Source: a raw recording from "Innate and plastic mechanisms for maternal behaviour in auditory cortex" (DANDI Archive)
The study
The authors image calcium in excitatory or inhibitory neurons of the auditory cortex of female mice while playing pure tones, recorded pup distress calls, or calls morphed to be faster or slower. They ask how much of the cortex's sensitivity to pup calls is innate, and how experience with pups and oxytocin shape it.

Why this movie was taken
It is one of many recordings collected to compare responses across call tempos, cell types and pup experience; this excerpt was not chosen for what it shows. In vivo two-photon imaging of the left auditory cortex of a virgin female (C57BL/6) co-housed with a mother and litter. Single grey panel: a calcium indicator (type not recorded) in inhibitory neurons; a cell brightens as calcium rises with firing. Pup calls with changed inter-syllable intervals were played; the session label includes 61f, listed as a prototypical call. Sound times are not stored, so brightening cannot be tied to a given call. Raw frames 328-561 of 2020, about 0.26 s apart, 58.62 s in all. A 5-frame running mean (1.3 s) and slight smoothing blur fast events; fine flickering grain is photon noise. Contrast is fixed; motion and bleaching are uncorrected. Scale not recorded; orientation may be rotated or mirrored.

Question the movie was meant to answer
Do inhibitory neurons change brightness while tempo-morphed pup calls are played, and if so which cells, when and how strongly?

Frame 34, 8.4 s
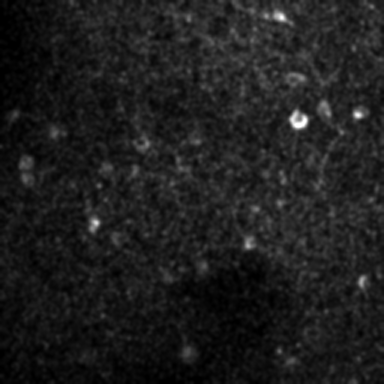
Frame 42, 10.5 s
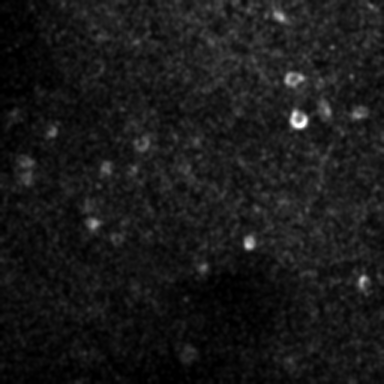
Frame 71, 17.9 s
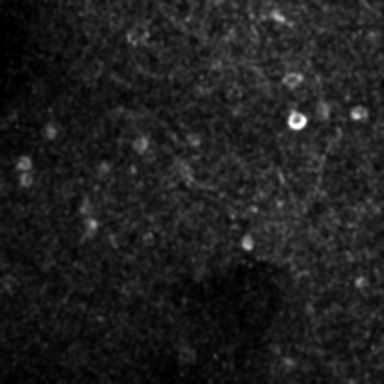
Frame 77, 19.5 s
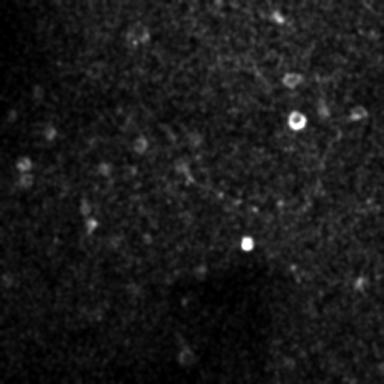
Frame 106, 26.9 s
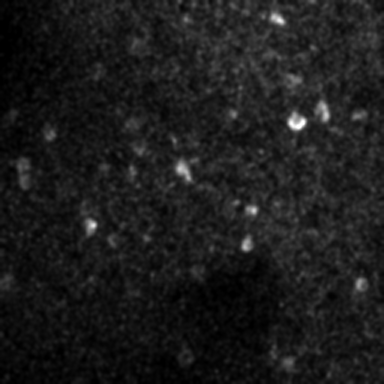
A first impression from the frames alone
The neuropil cycle is close to 40 raw frames, and its onsets fall near multiples of 40 in the raw recording. Seen and measured in the notes: the five shared neuropil peaks (8.7, 18.4, 28.9, 39.2, 49.7 s) are about 10.25 s apart on average, which is 40 frames at 0.256 s. Converting the noted onsets (about 7.7, 17.4, 28.2, 37.9, 48.6 s) to raw frames gives about 358, 396, 438, 476 and 518. If the 5-frame mean is centred, it advances onsets by up to 2 frames, so the true onsets could be near 360, 398, 440, 478 and 520. Inference: sounds may be presented every 40 frames counted from the start of the recording. The total of 2020 frames would then fit about 50 presentations, and the lost stimulus times might be partly recoverable. A constant phase follows from the spacing alone; the extra coincidence is that the phase is near zero, which has roughly a one in ten chance. The main rival is a 0.1 Hz body or vascular rhythm, but the abrupt onsets and 2 to 3 s durations fit that less well.

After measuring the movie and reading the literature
Hidden sound schedule shows in cortical background glow
In one mouse's hearing cortex, 14 of 16 strong flashes of the diffuse background glow fall at the same point of a 40-frame (10.24 s) cycle counted from the first frame of each of three recordings, which suggests, without a sound log to prove it, that pup calls were played on that schedule.

What is missing comes first: there is no stimulus log, no silent control and no full-length file here, so the cause of the flashes is inferred. The source paper could not be opened.

Inhibitory neurons fill auditory cortex with a mesh of fine processes, and when many are active together the mesh brightens. Here it does so five times in a minute. The first reader proposed a 40-frame spacing, starts near multiples of 40 from the beginning of the recording, and a playback schedule behind it.

The observation holds. Peaks fall at raw frames 364, 402, 443, 483 and 524; fitted onsets come 1.0-2.1 frames after the multiples of 40. The rise of 20-48% scales with local brightness and ignores lateral drift.

The decisive question is whether other recordings share the grid, since a body rhythm cannot know when the microscope started. In three recordings of this mouse, 14 of 16 strong flashes fall 1-8 frames after a multiple of 40, including 9 of 11 in the two recordings not used to form the idea. A joint scan with only frame zero in common peaks at 40.00, scan-corrected p = 0.008-0.009. File lengths of 2020, 1220 and 820 frames are all 40N + 20. The five-frame averaging blurs onsets but cannot make the cycle: coloured noise treated alike reaches 98 at its 99.9th percentile against 142. The excerpts were cut from different parts of their files, which would scramble a false grid.

Several results weaken this. Without the discovery movie the scan gives 39.95 but p = 0.058; only the prediction of exactly 40 passes, p = 0.008. The pair 543 + 550 slightly prefers 41.35. Recording 550 has two strong flashes off the grid and alone prefers 20.4 frames. Two of 16 grid points are silent. My window was set after seeing folded plots; other widths give p up to 0.078 in 548. Single cells carry the grid weakly, at chance in 548. In three other mice 1 of 5 strong flashes is on the grid; EV44 is equivocal, EV104 and NV28 show nothing clear.

I therefore claim playback every 40 frames for EV31 only, about 85% likely. A focus or laser cycle locked to acquisition, or an arousal response to the trigger, is not formally excluded.

The biology is ordinary. Reliable, spatially coherent evoked neuropil signals are known from visual cortex, and fixed-interval playback is common. What remains new is practical: sound times, though not call identities, seem recoverable to a frame or two in this mouse. A stimulus log or the full raw files would settle it.

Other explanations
A. Free-running 0.1 Hz vascular or brain-state rhythm, about 4%. For: close to 0.1 Hz. Against: no reason to hold one phase against frame 0 in three recordings; brief upward flashes.
B. Rig artefact locked to acquisition (shutter, laser, light leak), about 5%. For: would also be locked to frame 0. Against: scales with local fluorescence, differs among bright spots, missing at 2 of 16 grid points, 20-48% within one movie. A laser-power or focus cycle is not formally excluded.
C. Startle, arousal or focus shift caused by a triggered event, about 5% as sole cause; it would still mean a 40-frame trial. Against: lateral shift does not track it. Focus and behaviour not measured.
D. Chance or processing, about 1%. Coloured noise given the same 5-frame mean reaches 98 at its 99.9th percentile against 142 observed.
E. Sounds every 20 frames with alternate ones ineffective: cannot be excluded for silent sounds. For: half-period peak of 65, all lengths also multiples of 20. Against: 1 of 16 strong flashes lies 21-28 frames into the cycle, and mean signal there is below average in all three EV31 movies.

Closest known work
Nearest opened: PMC5519560, mouse visual cortex: stimulus-evoked neuropil signals are more reliable than those of nearby cells and noise correlations are coherent to at least 200 um. Same: patch-wide evoked neuropil signal. Differs: visual cortex, known stimulus times, non-selective labelling. Left as new: only that the trial grid of this deposit can be inferred from the pictures.
PMC11538960 (opened): mouse auditory cortex two-photon, five syllables x 10 repeats at 5 s intervals; similar fixed-interval design, but young mice, other lab, neuropil subtracted.
PMC8387235 (opened): pup-call playback and photometry in left auditory cortex of co-housed virgins; no two-photon trial grid in the passages read.
PMC13321355 (opened): cites the source study; no imaging timing in the passages read.
PMC12119086, PMC11023696 (listed in a check, not opened): haemodynamic occlusion and vasomotion, for rival A.

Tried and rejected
The grid in other mice: joint scan of the three peaks at 68.5, p = 0.44 at 40. EV44 is equivocal: window p = 0.004-0.052 over five windows and 4 of 7 flashes of 10% on grid, but 0 of 2 at 20%, rising-edge p = 0.07, and one slow event dominates. EV104: window p = 0.19-0.41, 0 of 1 strong flash. NV28: p = 0.039-0.44, 1 of 2. Single movies do not fix the period within 39-41 frames (40.35, 40.97, 39.99). The cells' pooled rising edges exceed chance on the grid (p = 0.017, 0.013, 0.017) but their own best periods are 20.3, 44.4 and 20.2, and responding spots are 11, 4 and 2 of 40 in 543, 550 and 548, the last being chance level. The chance of three phases agreeing (7e-5) is not used: it ignores phase error. Stimulus identity from amplitudes: too few cycles. Later onsets in 548 (3.0-4.1 frames; three usable fits): no claim.

